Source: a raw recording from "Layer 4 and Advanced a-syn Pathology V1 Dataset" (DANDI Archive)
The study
Alpha-synuclein preformed fibrils, which seed Lewy-like aggregates, were injected into mouse primary visual cortex (V1). Neuronal calcium was then imaged there in vivo, to follow layer 4 activity 3-6 months after injection and, in a different mouse line, activity at a more advanced stage of pathology.

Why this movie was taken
It is one of many recordings in the collection, not chosen for what it shows. It is a two-photon recording of V1 in live Scnn1a-Cre:GCaMP8s mouse 1807, 4 months after injection; the file does not say whether this mouse got fibrils or was a control. GCaMP8s, targeted mainly to layer 4 excitatory neurons, brightens when they fire; it does not label aggregates. The run is labelled DG, read as drifting gratings; stimulus times are not stored. Left: fluorescence, fixed contrast. Right: same field, dF/F above each pixel's 30th percentile in this clip, black 0% to white +73%; fine speckle is noise, embossed edges are tissue motion. Raw rate 10 Hz, 4 raw frames averaged per movie frame (0.4 s), so faster changes are blurred. The clip covers 59.6 s, raw frames 871-1470 of 1500. Frames were rigidly aligned (largest shift 1 px) and smoothed; bleaching was not corrected. Depth and scale are not given; the picture may be rotated or mirrored.

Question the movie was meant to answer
Which labelled V1 neurons, if any, change in calcium during a visual stimulation run, when, and how are any changes distributed over the field and time?

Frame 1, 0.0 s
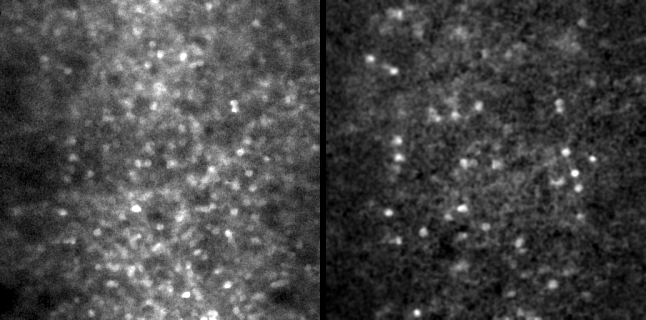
This is a patch of visual cortex in a living mouse, where layer 4 excitatory neurons receive visual input from the thalamus, process it with their neighbours and pass it mainly to layer 2/3. When such a neuron fires, calcium enters through voltage-gated channels and binds GCaMP8s; the signal then fades over hundreds of milliseconds as calcium is cleared, so each 0.4 s frame reports recent spiking rather than single spikes. In other mouse V1 work, drifting gratings drive subsets of cells tuned to orientation or direction, and these lie intermixed rather than in columns. The run probes which cells respond and when; alpha-synuclein seeding could alter this, but this animal's treatment is unknown.

The clip opens with the network already active. Roughly two to three dozen compact, soma-sized spots stand above their own baselines, scattered among many labelled neurons that remain quiet. Some active cells sit in pairs or small groups, while close neighbours stay near baseline, so the activity is sparse and cell-specific rather than a field-wide wave. The diffuse glow between somata probably comes from labelled dendrites, axons and out-of-focus cells. A cell that is bright in raw fluorescence need not be firing, since expression level also matters. Without stimulus times, this activity could be grating-driven or spontaneous.

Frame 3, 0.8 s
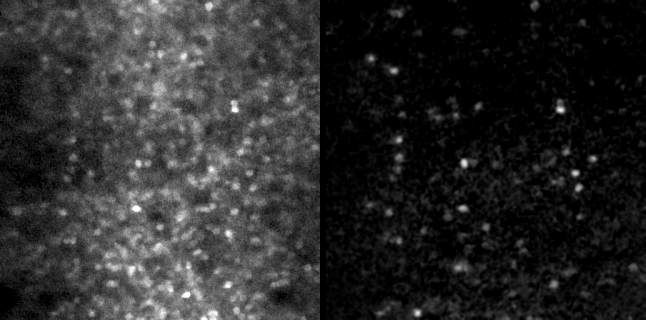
Many of the neurons active at the start are falling back toward baseline, while a few keep firing or fire more. The loose group in the upper middle of the field and several cells on the right dim progressively over 0.8 s, as expected when spiking slows and calcium is pumped out or buffered faster than new spikes add it. By contrast, one member of a side-by-side pair near the centre brightens, and the lower cell of a touching pair to its upper right gains on its partner. Another soma at the top edge also becomes active. Immediate neighbours therefore diverge, which argues for separate inputs or tuning rather than one shared network event.

The diffuse signal between somata also drops, most strongly in the upper half. The fine texture of the tissue does not change as it falls, so a fall in shared dendritic and axonal activity is more likely than the brain moving out of focus. Neuropil light also leaks into the somata, so some of the faint somatic dimming may not be reduced firing.

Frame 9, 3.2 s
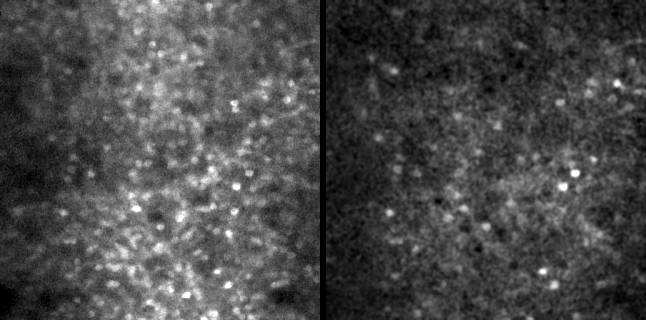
Layer 4 activity passes from one sparse set of neurons to another. Most of the earlier active cells, including the central pair, sink close to baseline by about 2.0 s, as expected when firing slows and calcium is cleared; the upper-right touching pair fades more slowly. One neuron right of centre stays bright throughout, so it probably keeps spiking. From 2.4 s its lower-left neighbour joins in, rising from faint to very bright within 0.8 s. A cell near the bottom and then one at the upper right follow, so recruitment is staggered.

Diffuse signal also climbs from 2.4 s, first right of centre and then across the field. Such a rise fits growing activity in dendrites and local axons, perhaps at a grating onset or with a change in arousal; the tissue texture stays constant, so movement is a weaker explanation. The diffuse glow also jumped and vanished between 0.8 and 1.6 s, so shared signal in this field can come and go within a single 0.4 s step.

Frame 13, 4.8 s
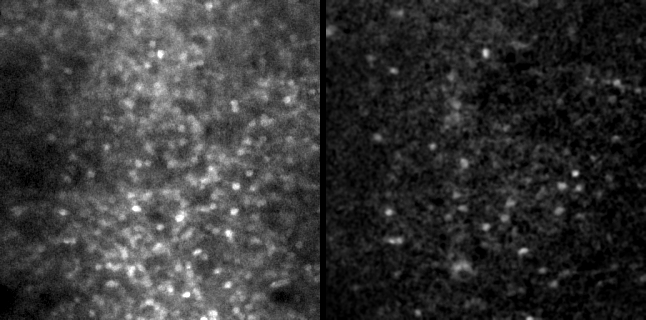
The shared activity subsides while individual layer 4 neurons keep taking turns. The diffuse signal stays raised and peaks at 4.0 s, then drops across most of the field by 4.8 s without any change in tissue texture, so dendritic and axonal activity is probably falling. The bright pair right of centre fades gradually, consistent with slowing spiking and calcium clearance, and the upper of the two bottom cells declines sooner than its partner.

Other neurons rise against this trend. A third cell beside the bright pair climbs from 3.6 s and is brightest at 4.0-4.4 s; a neuron in the upper middle switches on from 4.0 s and is strong by 4.8 s, when another in the lower right-centre also appears. Rising somata over a falling background cannot be just neuropil spillover, so these cells probably have their own inputs.

Two patches broader than a soma, one above the other left of centre, also brighten by 4.4 s and outlast the general drop. They may be local neurites or out-of-focus cells.

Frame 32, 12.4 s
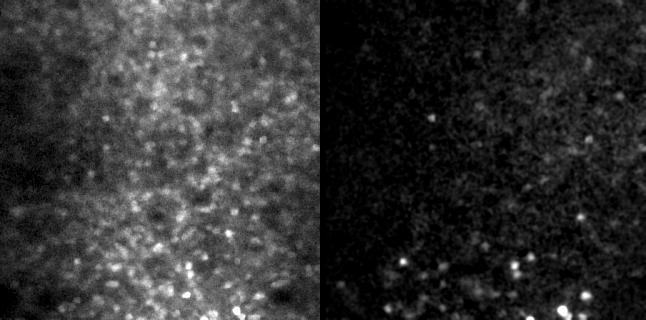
Layer 4 activity moves into the lower field while the tissue itself briefly shifts, and the shared signal then falls to its lowest level so far. Between 6.0 and 7.6 s the fine texture changes and several resting cells look different, which points to a small axial displacement, so somata seen only then need caution. A lower-left-centre neuron is brightest at 6.4-7.2 s and decays over seconds, still standing out near 12 s. In a touching pair above it, one neuron leads at 6.0 s, but its partner dominates by 7.2 s and outlasts it. Both survive the texture's recovery, so they probably fired, although displacement may exaggerate the handover.

At 8.0-8.8 s diffuse signal and somata dim together almost everywhere, in raw fluorescence too. This may be a network lull, but the texture has not fully recovered, so lingering displacement may contribute. As it ends, an upper-middle neuron fires from 9.2 s and is strong at 10.0 s with almost no diffuse signal around it, a clear case of its own drive.

In a stacked pair near the bottom, dominance passes from the lower to the upper cell by 11.2 s, when a cluster at the bottom edge is strongly active. One of its cells, near the right, was also bright at 6.0 s, which could reflect a repeated stimulus or spontaneous refiring. Diffuse signal returns, strongest at upper right by 12.4 s.

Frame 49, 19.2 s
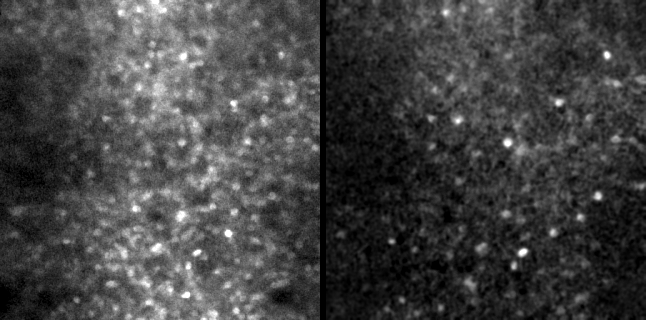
Layer 4 gives up one long-lasting set of active neurons and recruits another. The cluster at the bottom edge stays elevated through 16.4 s, about five seconds after it was first seen strongly active. Calcium clearance is too quick to account for that, so these cells probably kept spiking. They fade by 16.8 s and are near baseline by 18.0 s. Meanwhile a neuron in the upper left-centre brightens from 14.0 s and holds until about 17.2 s.

Diffuse signal comes and goes repeatedly: it falls at 13.6 s, rises at 15.6 s, nearly vanishes at 18.0 s and returns from 18.4 s, strongest in the upper field by 19.2 s. Shared neurite activity, perhaps paced by stimuli or arousal, could do this.

The 19.2 s set is scattered and mostly new. Two of its cells were already visible in the 18.0 s low: one in the upper right-centre, and one in the lower right-centre that was already strong at 17.6 s. Their recruitment therefore probably began before the diffuse rise, so the rise alone does not explain them.

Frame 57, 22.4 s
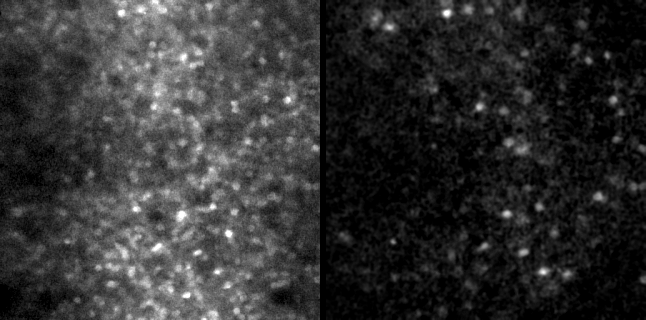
A burst of local activity builds among layer 4 neurons right of centre, peaks near 20.0 s, and gives way to cells far apart. The neuron that was strong at 19.2 s is joined at 19.6 s by its neighbour, which is brightest at 20.0-20.4 s and dominates through 21.2 s, so it probably kept spiking. A touching pair to their upper left also peaks at 20.0 s and then weakens. Around these cells the diffuse signal rises far more than elsewhere in the field, which fits local neurites excited together by shared thalamic input or by recurrent connections.

Most of the other 19.2 s cells decline within one to two seconds, but the one at the right, above the lower third, is near baseline by 22.0 s and visible again at 22.4 s, suggesting a second burst. By 22.4 s somata are also active at the top edge, in the upper left and as a pair near the bottom, while diffuse signal is low. Neuropil spillover therefore cannot explain them.

Diffuse signal drops at 20.8 s, returns at 21.2 s and is low again by 22.0 s. The dominant neuron stays bright through the first dip, so its activity is not tied to the shared signal.

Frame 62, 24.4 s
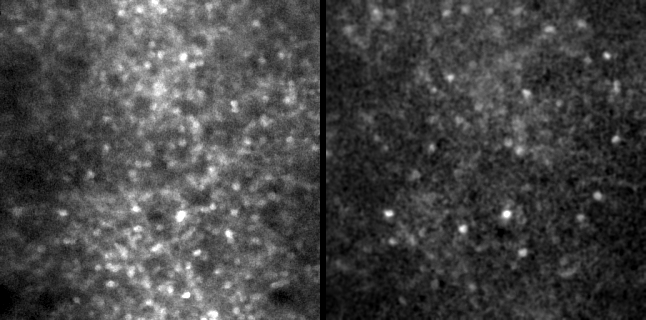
Layer 4 recruits a staggered new set of neurons, then part of it fades as other cells join. The bottom pair dims by 22.8 s, just as a loose group of four in the upper left-centre appears. The four peak around 23.2-23.6 s but do not decline together: the uppermost is still distinct at 24.4 s, while the others sink toward background. A neuron below them peaks later, at 23.6 s. Clustered cells could share thalamic input or local connections, but their different durations suggest separate drive.

In the lower half, a central neuron strengthens by 22.8 s and remains bright at 24.4 s, probably through continued spiking. By 24.4 s a lower-left cell rises sharply and another appears right of centre in the upper half.

Diffuse signal nearly vanishes at 24.0 s and rebounds by 24.4 s. Most somata dim with it, yet they stay as far above their surroundings as before and the tissue texture does not change. A brief dip in shared neuropil signal, which also leaks into the somata, is therefore more likely than movement or a synchronous pause in firing.

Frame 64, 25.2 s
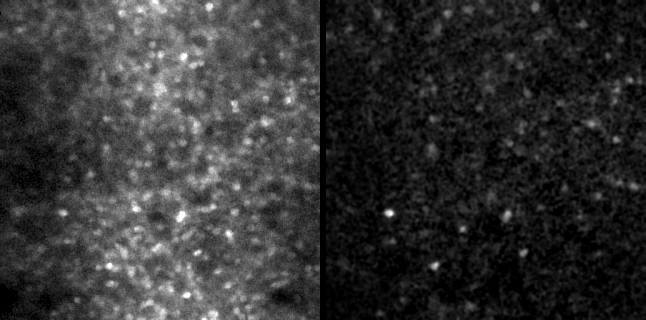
Layer 4 activity thins out again, with a few neurons holding on or switching on as the rest subside. Diffuse signal falls stepwise through 24.8 s and by 25.2 s is less than half its 24.4 s level. Most somata from 24.4 s dim with it, including the upper right-centre cell and the central lower-half neuron that had probably kept spiking. Slowing spiking and calcium clearance explain this well, because the tissue texture holds steady.

The lower-left neuron instead stays bright throughout, so it probably keeps firing rather than simply decaying from its earlier rise. Below and to its right, another cell is faint at 24.8 s and distinct by 25.2 s, in raw fluorescence too. Its rise against the falling background points to its own drive.

Near the right edge, a soma and short rows of spots also emerge. The rows could be neurites or neighbouring cells becoming active.

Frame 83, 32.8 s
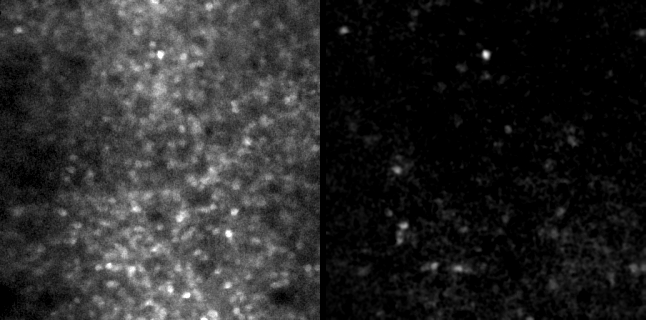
Layer 4 falls nearly silent twice, and each spell is broken by a field-wide rise in shared signal. Most somata and the diffuse signal sit at or below baseline at 26.0-27.2 s and again at 29.6-31.6 s. In between, diffuse signal rises everywhere at 28.0-28.4 s, and it does so again at 32.0-32.4 s before collapsing at 32.8 s. With the rise at 24.4 s these come about 4 s apart, which suggests a repeated input such as successive gratings; in layer 2/3 of mouse V1, gratings drive neuropil more reliably than single somata [PMC5519560]. The tissue texture stays constant and the signal returns to earlier levels, so displacement and bleaching explain the lulls poorly.

The lower-left neuron stays well above its surroundings through 27.6 s and only then fades, consistent with continued spiking that tapers off. During the first rise, cells in the upper middle, at the upper-left edge and in the lower right-centre appear, and the cell below and to the right of the lower-left neuron brightens again. All four dim by 30.4 s.

The upper-middle and upper-left cells return with the second rise. The upper-middle neuron is brightest at 32.4 s and remains the strongest at 32.8 s although diffuse signal has gone, so it probably fires a second burst.

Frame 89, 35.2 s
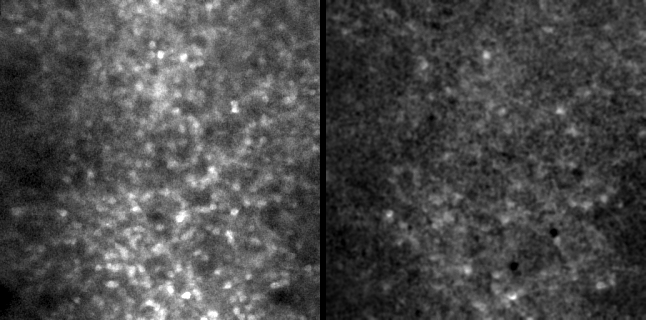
Layer 4 stays nearly silent for two more seconds, then signal jumps across the whole field within one frame. The upper-middle neuron dims by 33.6 s, is distinct again at 34.0 s and fades gradually; it may have fired again. The upper-left cell and the lower-left group sink toward baseline by 34.0 s, as does the stretched row near the bottom, consistent with calcium clearing after firing stops.

At 35.2 s raw fluorescence rises by about a quarter almost everywhere, in proportion to local brightness, and somata stand out at the lower left, in the upper left-centre, at the upper right-centre and near the bottom edge. The fine texture does not change, so a synchronous input to dendrites and axons, from a grating or an arousal change, fits better than tissue displacement. The jump comes about 3 s after the previous field-wide rise.

Two somata look dark against it. Both fired strongly earlier, which set their baselines high, and both are now silent. One brightens with its surroundings; the other rises less while a small profile touching it lights up, changing its outline although neighbouring cells do not move. Which of the bright somata truly fired is not yet clear, since shared signal also leaks into them.

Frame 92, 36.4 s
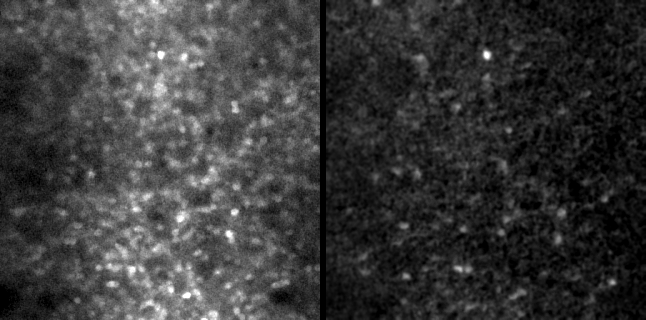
One layer 4 neuron in the upper middle now fires strongly while the field-wide signal around it collapses. Already raised at 35.2 s, it climbs steeply by 35.6 s, is brightest around 36.0 s and remains bright at 36.4 s, in raw fluorescence too. Its rise and persistence suggest a burst or sustained spiking, and its contrast with the surroundings rules out neuropil spillover as the main source.

Diffuse signal stays raised through 36.0 s, then falls within one frame, most deeply on the right. The tissue texture is unchanged at both the rise and the fall, so a shared input to neurites lasting about 1.2 s is the simpler reading. The two dark somata blend back in as the background falls and, in one case, as the cell itself brightens.

Several somata from that jump do not last: the lower-left one is lost by 35.6 s. A different lower-left cell and a stretched pair near the bottom stand out by 36.0 s and survive the drop, so they are probably active in their own right.

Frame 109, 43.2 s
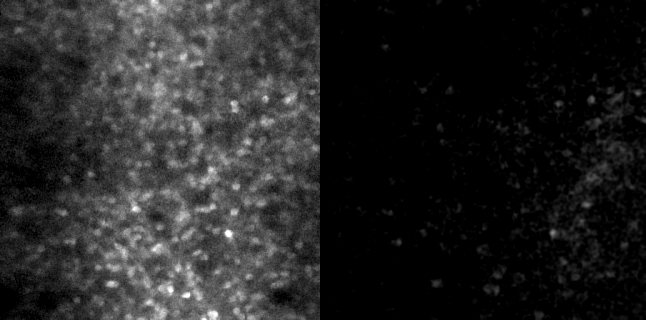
Layer 4 falls back into near silence, then renewed activity concentrates on the right side. The upper-middle neuron fades to a weak signal by 37.6 s and a trace by 38.8 s, consistent with its burst ending and calcium being cleared. A second cell below and to its left flares at 36.8 s, when diffuse signal is already falling, and is gone by 38.0 s.

Diffuse signal returns from 39.2 s and peaks at 39.6 s, about 4 s after the previous field-wide rise, and two somata at the upper right and right edge switch on with it. They are most distinct from their surroundings at 40.0 s and still stand out at 40.8 s after the diffuse signal has collapsed, so they probably fired themselves. A smaller diffuse rise follows at 41.2 s. The neuron just above the right-edge cell peaks at 41.6 s and by 42.0 s dominates a small active cluster, in raw fluorescence too, while almost everything else is silent. Nearby cells may share excitatory input, yet they again peak at different times.

By 43.2 s the cluster weakens as diffuse signal rises over the right side only, and a lower right-centre soma reappears. This could be local neurite activity.

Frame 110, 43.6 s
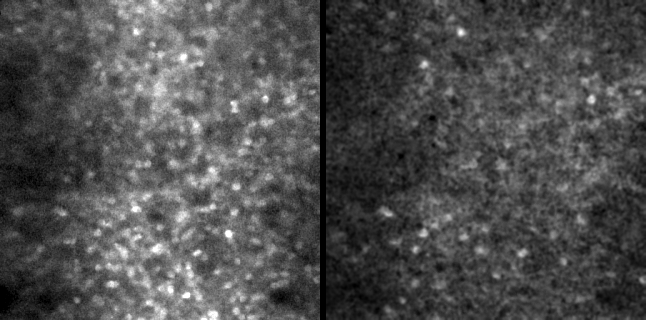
Signal jumps across nearly the whole layer 4 field within one frame, ending the lull, much as at 35.2 s. Raw fluorescence rises by about a quarter in 0.4 s, in dim and bright tissue alike. GCaMP8s can rise this fast, and the jump comes about 4 s after the 39.6 s rise, in step with those before it. Regularly repeated thalamic drive, such as successive gratings, exciting many dendrites and axons is therefore plausible, although stimulus times are not stored. The tissue texture does not change, so displacement is unlikely.

Two small spots left of centre look dark against the rise. The clearer one is a soma that fired earlier, so its baseline was set high, and is now quiet; in raw fluorescence it still brightens, only less than its surroundings. The lower right-centre soma that reappeared at 43.2 s no longer stands out.

A few neurons exceed the diffuse rise and are better candidates for firing. One near the top, left of centre, becomes distinct in raw fluorescence as well, as does a fainter cell below and to its left. A right-side neuron already visible at 43.2 s brightens only as much as its surroundings, so its own firing need not have increased. Several lower-field somata also appear, but whether they spiked depends on whether they outlast the background.

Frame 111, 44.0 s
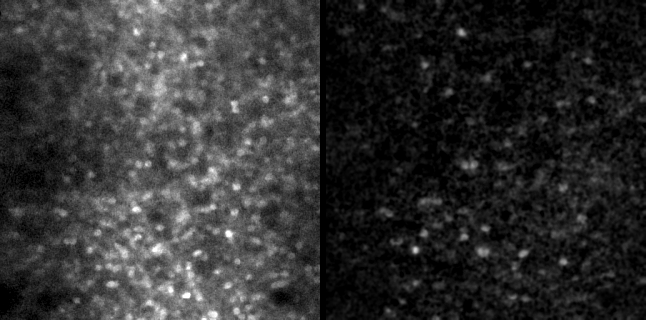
The shared signal collapses across the layer 4 field within one frame, leaving a sparse, scattered set of active somata. Raw fluorescence falls by about an eighth almost uniformly. Such a drop within 0.4 s is compatible with GCaMP8s, whose half-decay in fly visual neurons is about 0.2 s [PMC10060165], after a brief shared input to dendrites and axons. The tissue texture is unchanged through the rise and fall, so movement out of focus and back is unlikely.

The neuron near the top, left of centre, and the fainter cell below and to its left outlast the collapse, though dimmer, which supports real firing in both. The right-side neuron drops to a weak spot but keeps the same contrast with its surroundings, so the fall mostly reflects the shared signal and says little about its spiking.

Several lower-field somata also survive. A lower-left cell and one in the lower middle become clearer against the falling background, as does a side-by-side pair near the centre that was only a faint smear at 43.6 s. Neuropil spillover cannot explain these, so they were probably recruited individually. Another lower-left soma fades with the background, making its firing less certain.

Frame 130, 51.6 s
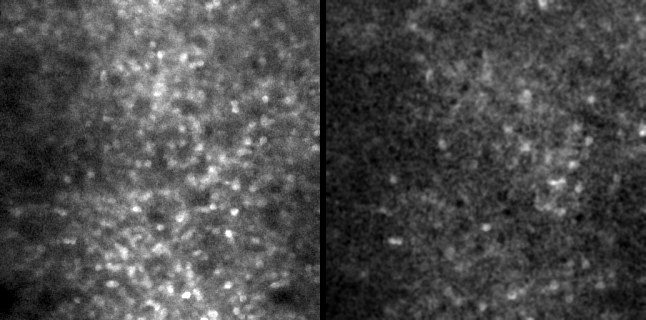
Layer 4 passes strong activity from neuron to neuron through a mostly quiet field. A lower-left-centre cell is bright from 44.8 s and still strong at 47.6 s. By 46.4 s the right member of the central pair far outshines its partner, in raw fluorescence too. It stays bright through 48.8 s and is distinct at 49.2 s as diffuse signal nearly vanishes, then is faint by 50.4 s, so it probably kept spiking before calcium cleared. Its partner never follows, so the two did not share their firing. A lower-left cell switches on with a diffuse rise at 47.2 s, stays strong to 48.0 s and fades.

One upper-right neuron is active three times, around 45.6-46.0 s, at 47.2 s and, after sinking to near baseline at 48.8 s, most strongly at 50.4 s; it is weaker by 51.6 s. Repeated bursts in one cell could follow repeated stimuli or be spontaneous.

By 51.6 s diffuse signal rises widely, about 4 s after the 47.2 s rise and strongest right of centre, with a loose group of somata and a bright right-edge cell. Shared or local excitation is likely. A bright bar in that group appears where a small process lies against a soma, and neighbouring cells keep their positions, so a neurite lighting up explains it better than displacement.

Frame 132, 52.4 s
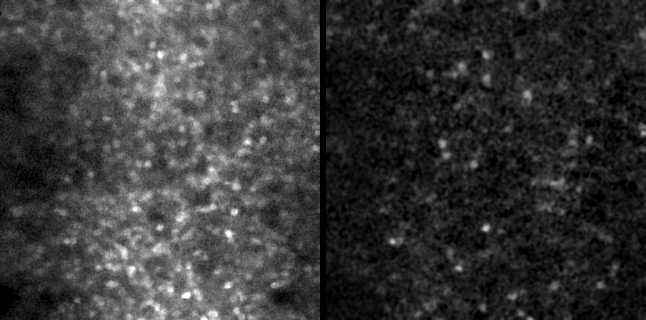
Layer 4 shifts from broad activity right of centre to a sparse set of neurons farther left. Diffuse signal falls in two steps, by 52.0 s and again by 52.4 s. The loose right-centre group sinks with it and the right-edge cell dims. Ending neurite input and calcium clearance can explain this, and the tissue texture stays constant. One soma beside the stretched bar brightens at 52.0 s before fading, so that group does not decline in unison.

Against this fall, two stacked somata in the upper middle emerge faintly at 52.0 s and are clear by 52.4 s, with a third to their left. Left of centre, an already active cell gains a lower neighbour, while a lower-middle cell appears. Their rise suggests individual drive rather than spillover. The central lower-half neuron stays bright throughout, so it probably keeps spiking.

The bar outlasts the diffuse signal, though weaker, as expected if touching active cells or a neurite produce it.

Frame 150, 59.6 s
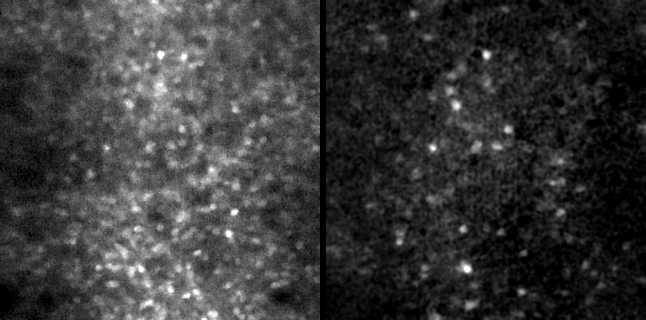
Layer 4 ends the clip with a few neurons repeatedly or continuously active while others come and go around them. The uppermost of the stacked upper-middle somata waxes and wanes: it is brightest at 54.0 s, dips at 55.6 s, is strong again at 56.4-57.6 s, weakens at 58.4 s and is strong at 59.6 s, while the cell beneath it weakens early. Below and to their left, another neuron flares at 56.8-57.6 s and again from 58.8 s. Near the bottom, activity passes from one of two touching neurons at 53.6 s to its right neighbour by 55.2 s. That neighbour then stays bright even when diffuse signal is gone, so it probably keeps spiking. The central lower-half neuron is lost by 53.6 s, and the stacked pair left of centre by 57.2 s.

A cell just above centre appears at 56.0 s, peaks around 57.2 s and then declines. Diffuse signal rises at 54.0 s and 56.0 s and nearly vanishes at 58.4 s, dimming most somata, several of which recover by 59.6 s. The tissue texture does not change, so a network lull fits better than movement. A new cell left of centre switches on in the last frame.

Without stimulus times or treatment, neither grating tuning nor a synuclein effect can be inferred.

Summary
Layer 4 excitatory neurons receive thalamic and local input. When they spike, calcium enters and brightens GCaMP8s, and the signal fades as calcium is cleared. Here activity ran at two levels. Somatic activity was sparse and moved between changing sets of cells: about two to three dozen somata at 0.0 s, a lower-field cluster at 11.2-16.4 s, a right-centre group peaking at 20.0 s inside a local halo of diffuse signal, an upper left-centre group near 23.2 s, and single cells such as the upper-middle neuron at 36.0 s. Diffuse signal, probably from dendrites and axons, rose and fell over the whole field. From about 24 s its main rises came roughly every 4 s (24.4, 28.4, 32.4, 35.2-36.0, 39.6, 43.6, 47.2, 51.6 and 56.0 s), with near silence between several of them. The 35.2 and 43.6 s rises lifted raw fluorescence by about a quarter in 0.4 s without changing the tissue's texture, so displacement is unlikely; the clear displacement came at 6.0-7.6 s. Touching neighbours often differed in timing. Brief events probably reflect short bursts, and multi-second elevations continued spiking.

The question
The movie answers this partly. A minority of labelled neurons changed calcium at any time, in scattered positions and sometimes in small clusters. The best evidence is somata rising or standing out while diffuse signal was low or falling: 4.8, 10.0, 22.4, 25.2, 36.4 and 52.4 s. The diffuse signal adds a shared component with a period of about 4 s, in phase across the field. Three of four other grating recordings from this collection, including two from this mouse, show the same period clearly; it was not significant in the fourth or in a spontaneous run from another mouse. That makes repeated visual drive the likeliest cause, but stimulus times are not stored. Somatic onsets did not follow the rhythm clearly once the shared signal was removed, so no single cell can be tied to a grating and tuning cannot be judged. Treatment is unknown, so the movie says nothing about a synuclein effect.

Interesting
1. The set of active cells renewed itself within about 10 s, yet partly returned. The upper-middle neuron and one below and to its left were active at 36.8 s and again at 59.6 s, and the active set at these times was more alike than in nearly all other widely separated pairs of frames, even without those two cells. This could be a recurring ensemble driven by a repeated grating, or spontaneous. Recurrence of the two cells is fairly certain; the ensemble is a guess. Test: align the full run to stimulus times and compare co-activity with shuffled data.

2. Some somata look dark during the 35.2 and 43.6 s rises. They had fired earlier, which raised their baselines, and later fell silent; most still brighten with the field in raw fluorescence. Active suppression is therefore not needed, although one cell rose less than its surroundings. Confidence is fairly high. Test: recompute the signal with a running baseline and subtract neuropil.

3. Some neurons stay bright for several seconds, such as the bottom cluster, while neighbours fire briefly. This could reflect sustained drive, arousal or altered excitability. Persistence is fairly certain, its cause unknown. Test: spike inference with pupil tracking, grey-screen periods, and matched control and fibril-injected mice.

